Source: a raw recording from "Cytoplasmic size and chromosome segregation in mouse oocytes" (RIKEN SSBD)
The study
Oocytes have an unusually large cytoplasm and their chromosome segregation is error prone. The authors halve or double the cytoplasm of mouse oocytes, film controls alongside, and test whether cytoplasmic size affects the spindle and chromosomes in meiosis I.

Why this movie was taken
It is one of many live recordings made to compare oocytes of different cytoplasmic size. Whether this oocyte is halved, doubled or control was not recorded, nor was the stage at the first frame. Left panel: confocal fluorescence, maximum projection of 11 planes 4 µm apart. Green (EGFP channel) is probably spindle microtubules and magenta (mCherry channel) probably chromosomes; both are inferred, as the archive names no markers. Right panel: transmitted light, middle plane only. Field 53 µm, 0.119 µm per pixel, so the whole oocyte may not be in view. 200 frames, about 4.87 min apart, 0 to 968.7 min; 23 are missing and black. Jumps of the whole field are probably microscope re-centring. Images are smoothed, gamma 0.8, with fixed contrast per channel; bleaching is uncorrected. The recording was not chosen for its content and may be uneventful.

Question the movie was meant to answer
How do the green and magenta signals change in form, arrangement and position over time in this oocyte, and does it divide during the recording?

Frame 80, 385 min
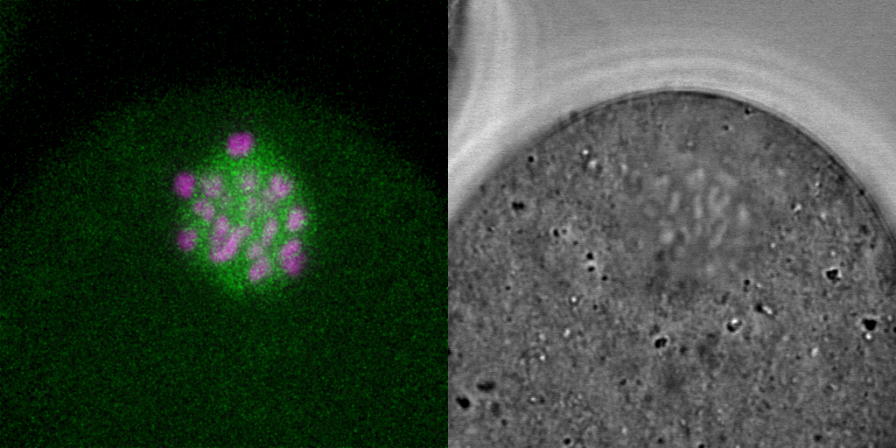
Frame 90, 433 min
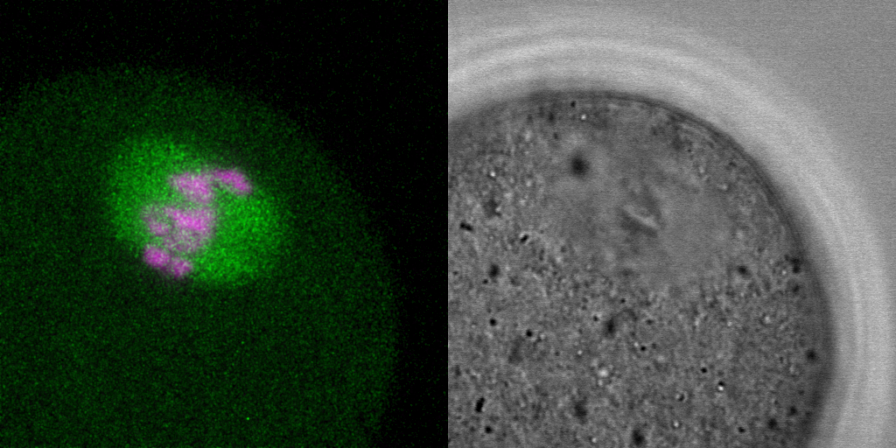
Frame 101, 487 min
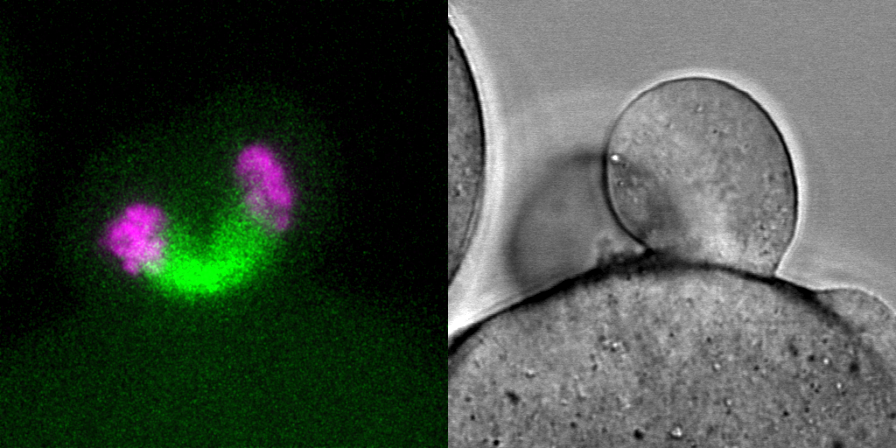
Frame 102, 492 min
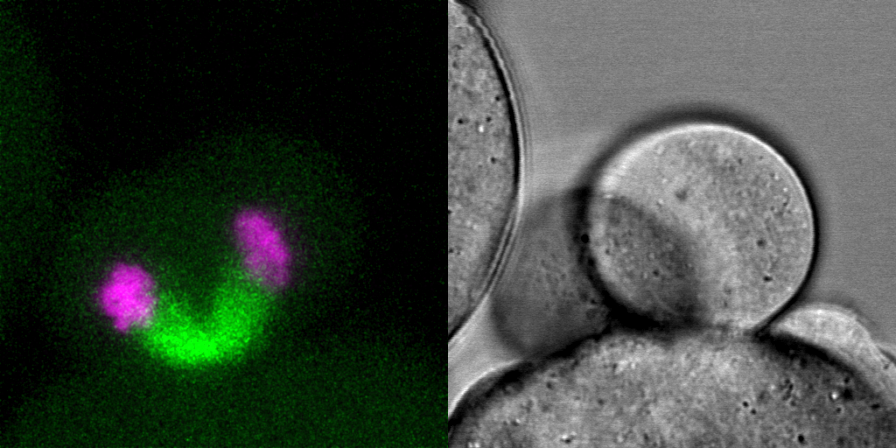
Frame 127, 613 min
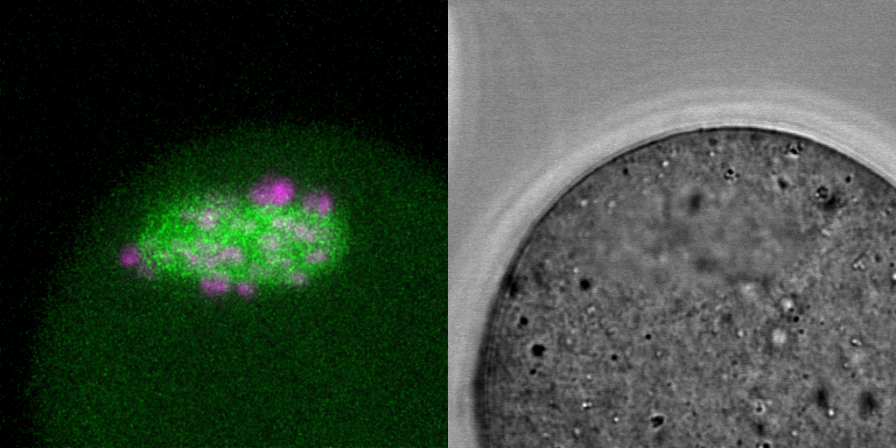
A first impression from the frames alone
Both anaphase I chromosome sets leave the main cell in separate protrusions, and both protrusions are taken back. Seen: the sets are apart by 472 min. At 487-497 min each projects in its own large lobe, with no chromosomes in the imaged part of the main cell, and by 574 min the contour is single again. Known: mouse meiosis I normally expels one set in one polar body, while a cortex-parallel anaphase II spindle can raise paired bulges (PMC8448345). Inference: near-parallel spindle orientation induced a lobe over each set, and neither was sealed off. Had the necks closed, the main cell could have lost its whole genome. A small cell, where spindle length is large relative to cortical curvature, might favour this, but the treatment is unrecorded.

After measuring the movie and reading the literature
Oocyte pushes out both chromosome sets, retracts both
In one mouse egg cell (1 of 3 filmed through the first division) both separated chromosome sets bulged out side by side instead of only one being discarded, then the bulges sank back and the chromosomes ended up together in one spindle.

What cannot be settled comes first: this is one oocyte of three seen dividing, its treatment is unrecorded, and cause was not tested. The raw 3D stack, cortical markers and further oocytes needed for that were not available.

Mouse meiosis I normally pushes one chromosome set into a small polar body and keeps the other. Here neither set stayed put. Anaphase began by 472 min with a cortical fold over the midzone, and two lobes then rose side by side, each over a set. Over 15 circle fits to the main body, both sets were inside at frames 98-99, both outside at frame 100 (1.4 to 5.7 µm), and outside or at the edge at 101-102 (-1.1 to +10.0 µm). My earlier +9 µm at frame 102 was fit-dependent. The same measure on L41 finds one set out and one in. The lobes reached about 30 µm, joined broadly with the body, and by 584 min the cell was round with two spindles merging.

Could projection have made this? A set beyond every imaged cross-section of the body cannot be inside it, and the lobes are seen independently in single-plane transmitted light. But the body's edge under the lobes is inferred from a circle, projection cannot separate two lobes from one bilobed outgrowth, and all angles are 2D.

Magenta signal halved in L19 (820 to 446), which made a polar body, and did not here (763 to 903, then 1196). The rise is unexplained, so it argues only against loss of a set.

On cause, the axis joining the sets was 55-72° from the radius at frame 98 and 71-90° after. L19 started at 64° and turned to 10°; L41 was at 6-20° when first seen in anaphase. So starting angle and small size do not suffice, which counts against the first reader's inference. Whether lack of rotation caused the two lobes or followed from them is open. Rotation fits the published account of anaphase II, where two protrusions form and one collapses (PMC8448345). In meiosis I, non-perpendicular spindles with no pole or one pole protruding are reported (PMC6168559). What remains new is a single meiosis I case with both lobes occupied and both withdrawn.

The source paper was not readable beyond its abstract, and the search covered open papers only. Zona removal, bisection or light damage may have contributed: no zona is visible and debris lies at the furrow.

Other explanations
1. One bilobed outgrowth holding both sets and part of the midzone, cleft by the furrow (25%, partly the same event). For: at frames 100-102 they share one wide base in the projection. Against: two separate spheres in different focal planes in transmitted light. Needs the 3D stack.
2. An aborted near-symmetric cleavage, the lobes being two daughters (20% for frames 105-116). For: lobes reach about 30 µm and join the body broadly; cortical non-perpendicular spindles can cleave near-symmetrically (PMC6168559). Against: at frames 99-104 both lobes lie beyond a large body with no chromosomes in view.
3. Projection, re-centring or cell-switch artefact (under 5%). Against: lobes appear independently in single-plane transmitted light, frame-to-frame continuity, no halving of magenta. For: one set is mostly out of view at frames 110-112 and frame 109 is black.
4. Damage from zona removal, bisection or light (contributor, cannot be excluded). For: no zona is visible, debris at the furrow at frames 112-119. Against: L19 and L41 divided in the same dataset.
These overlap, so figures do not sum to 100.

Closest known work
Nearest: PMC8448345 (opened, passages). In anaphase II two protrusions form over the two chromatid sets, the spindle rotates, one becomes the polar body and the other collapses. Same: paired bulges with a furrow between. Differs: meiosis II, one set stays in, a polar body forms. Left as new: one meiosis I case in which both lobes hold a set outside the body and both return.
PMC6168559 (opened, passages): meiosis I, non-perpendicular cortical spindles; neither pole protrudes (near-symmetric, n=11) or one does (asymmetric, n=13). No case with both in the text read.
PMC3690527 (opened, passages): Cdc42-GTP in the two anaphase II protrusions. Differs: meiosis II.
PMC3179692 (opened, passages): cap protrusion and unilateral furrow in anaphase II. Differs: meiosis II.
PMC7162913 (opened, passages): low nocodazole sends all maternal chromosomes into the second polar body. Differs: drug, meiosis II, no segregation.
PMC7341875 (opened, one passage, abstract seen): long spindles and deep furrows; nothing on paired retraction seen.

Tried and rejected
Small size as a sufficient cause: L19, of similar apparent diameter, divided normally.
Starting angle as a sufficient cause: L19 began at 64° and divided normally.
My own +9.1/+8.4 µm at frame 102: not robust to the fit, replaced by -0.4 to +7.5.
Loss of one set: magenta did not halve in main but did in L19.
Whole-contour circle fits failed in several L19 and L33 frames and for elongated L41; not used there.

